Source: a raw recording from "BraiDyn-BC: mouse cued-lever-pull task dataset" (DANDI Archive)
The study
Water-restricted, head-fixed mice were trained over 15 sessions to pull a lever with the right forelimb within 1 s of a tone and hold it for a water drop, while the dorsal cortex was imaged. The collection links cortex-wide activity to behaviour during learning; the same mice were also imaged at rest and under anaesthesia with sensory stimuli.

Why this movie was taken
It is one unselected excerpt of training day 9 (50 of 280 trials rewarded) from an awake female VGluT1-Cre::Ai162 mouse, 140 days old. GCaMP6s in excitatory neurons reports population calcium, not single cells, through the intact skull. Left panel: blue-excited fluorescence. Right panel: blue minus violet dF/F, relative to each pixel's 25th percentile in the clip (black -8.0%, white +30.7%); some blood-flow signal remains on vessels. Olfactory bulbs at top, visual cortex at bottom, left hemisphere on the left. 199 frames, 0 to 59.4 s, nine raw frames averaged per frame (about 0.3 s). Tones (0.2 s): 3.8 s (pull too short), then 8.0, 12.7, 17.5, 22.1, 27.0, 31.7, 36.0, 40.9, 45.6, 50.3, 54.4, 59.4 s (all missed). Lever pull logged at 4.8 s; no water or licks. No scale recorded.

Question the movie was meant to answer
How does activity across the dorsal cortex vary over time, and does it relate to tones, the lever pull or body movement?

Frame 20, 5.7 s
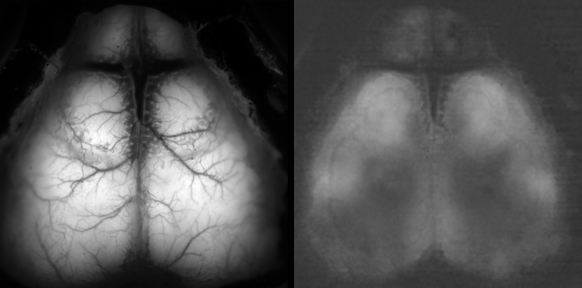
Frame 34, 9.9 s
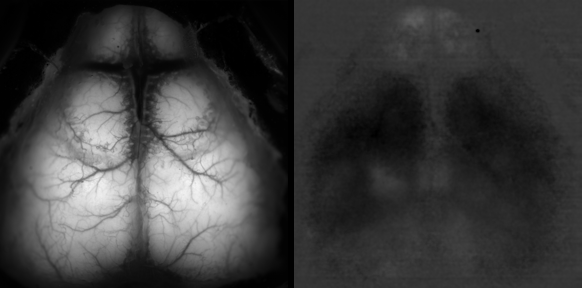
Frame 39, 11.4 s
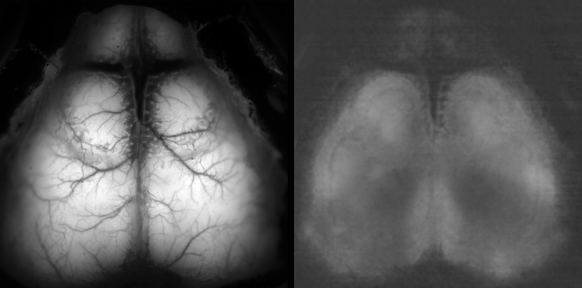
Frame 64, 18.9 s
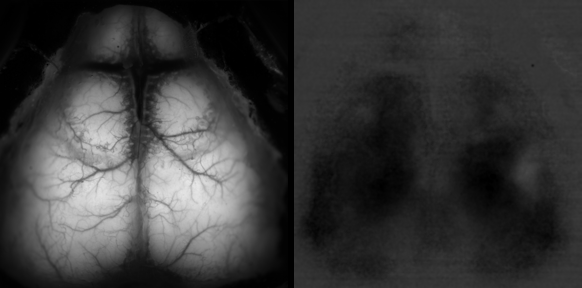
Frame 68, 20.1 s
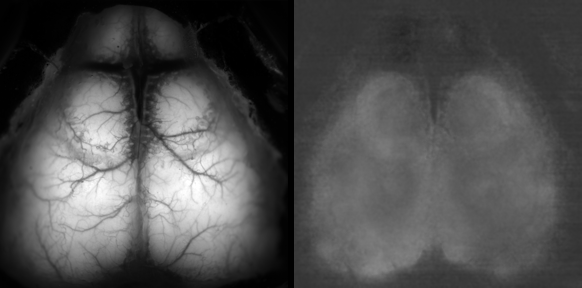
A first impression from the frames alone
Regional calcium signal falls faster than GCaMP6s decay would normally allow. Seen: the broad frontal–lateral elevation at 11.4 s is mostly gone at 11.7 s, and the anterolateral rim raised at 18.6 s is near or below reference at 18.9 s, except a right lateral patch. Established: GCaMP6s usually takes several hundred milliseconds or more to decay by half after brief activity, so stopping spikes alone should leave a longer tail. Inference: the violet-subtracted signal may include a fast non-calcium component (motion, illumination, violet-channel change, imperfect subtraction), or the summed neuropil signal may fall unusually fast. If it is technical, the 'pause in excitatory firing' reading of the troughs weakens.

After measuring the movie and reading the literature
Fast calcium drops can fit ordinary indicator decay
The brain signal of this awake mouse really does drop sharply within 0.3 s, the drop is in the raw calcium-sensitive light, and in this mouse it need not be faster than the indicator allows, because the awake baseline seems to sit well above the indicator's true floor, although that floor was measured in another session.

Three tests that would settle this could not be run: raw 30 Hz blue and violet traces, excitation power in each session, and a calcium-free floor in the same session. What follows concerns kinetics in one mouse.

The drops are real. In left frontal motor cortex blue fluorescence falls from 15.8 to 6.0% at 11.4->11.7 s; at 18.6->18.9 s the left anterolateral rim falls from 3.9 to -3.2% while a right lateral patch is spared. They are common: 5661 block falls above 5%, spread over 102 of 198 steps. Lateral somatosensory cortex does not fall fast at the second time point.

The technical reading is largely excluded. Of 5531 corrected falls above 5 points, only 0.3% have less than half their size in blue. Motion is at most 0.12 pixel, no frames repeat, and the falls are regional. Violet does contribute: 17-26% of two frontal blue falls at 39->40 are shared with it, and it makes up most of the small latS1 L change at 63->64. Averaging could blur but not speed a fall; the percentile baseline does create the appearance of dropping below zero.

The kinetic paradox depends on where zero lies. An indicator loses a fixed fraction of its height above its own floor. Under anaesthesia this mouse's sensory responses halve in about 0.74 s, the fastest steps in 0.50-0.61 s, and cortex sits a median 33.5% below the awake 25th percentile in raw counts. From that floor, 93 of 5661 falls (1.6%) beat 0.74 s and none beats 0.55 s; at rest, 209 and 6 of 4456 do. Published Thy1-GCaMP6s half-decays are 0.36-0.65 s (PMC4177405).

The weak point counts against me. Weakly modulated surroundings also dimmed, to 0.84-0.94 (cortex 0.67). If excitation was really 10% lower, 1.3% of falls beat 0.55 s (4.4% at rest); if 15% lower, 6.1% (16.4%) do. An envelope fit without that floor gives 0.35 s. So faster clearance in wakefulness remains open.

Steep falls occur in all four other awake movies, including three other mice, and not in the anaesthetised one, but the floor could be checked only in this mouse. That firing dropped from a raised level is inferred; the movie cannot show that it stopped. The practical message is ordinary: percentile-based dF/F cannot be tested against decay times unless the floor is known.

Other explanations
Truly faster calcium clearance or indicator decay awake than anaesthetised (about 20%, may coexist): supported by the envelope (0.35 s awake, 0.68 s anaesthetised) and by the residue at 0.85-0.90 power; not required at equal power. Floor and rate trade off, and the envelope is noise-sensitive.
Violet change or faulty subtraction (3%): only 0.3% of 5531 corrected falls are less than half blue. It does contribute locally, as in latS1 L at 63->64.
Motion (2%): shift at most 0.12 px, r=-0.04.
Blue flicker or splice (2%): regional pattern, olfactory bulb nearly flat, no duplicates.
Blood absorption seen by blue but not violet (3%): no reflectance channel, so untested.
Continuing spikes slowing anaesthetised decay: possible and untested; would make ordinary decay faster than measured and ease the paradox.

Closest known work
Nearest, opened: PMC4177405, Thy1-GCaMP6s half-decay 0.36+/-0.30 s (GP4.3) and 0.51+/-0.40 s (GP4.12) in visual cortex, 0.65+/-0.35 s in ALM during behaviour. Same: a sub-second range that covers these falls. Differs: two-photon, single cells, another line. Left as new: only a same-mouse floor check for one Ai162 mouse, not a new phenomenon.
PMC8060029 (opened): spike-triggered rise and decay constants in GCaMP6 lines; cells, values in a figure.
PMC6510533 (opened): wide-field GCaMP6, rectified derivative used to undo slow GCaMP6s kinetics; no fall-rate bound.
PMC5648115 (opened): wide-field GCaMP6f awake and anaesthetised, 0.4-4 Hz; no decay test.
PMC11116703, PMC8608657: not opened, search results only.

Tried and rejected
Clip minimum as zero: 98.5% of falls would beat 0.74 s, half-lives down to 0.06 s at the 1st percentile; rejected because the minimum is not a calcium-free floor.
Awake/anaesthetised comparison with zero 5 points below each minimum (0.32-0.51 s versus 0.99 s): withdrawn as a test, since the anaesthetised minimum already lies near its floor. Its own-floor fastest steps are 0.50-0.61 s.
Envelope fit of floor and rate: ill-determined; kept as evidence for the rival.
Dark skull patch as illumination control: about 51 counts, unusable. Weakly modulated pixels used instead; bins under 1% modulation are mostly misregistered or moving apparatus (rest/main 0.22-0.37), though they read 0.67-0.84.

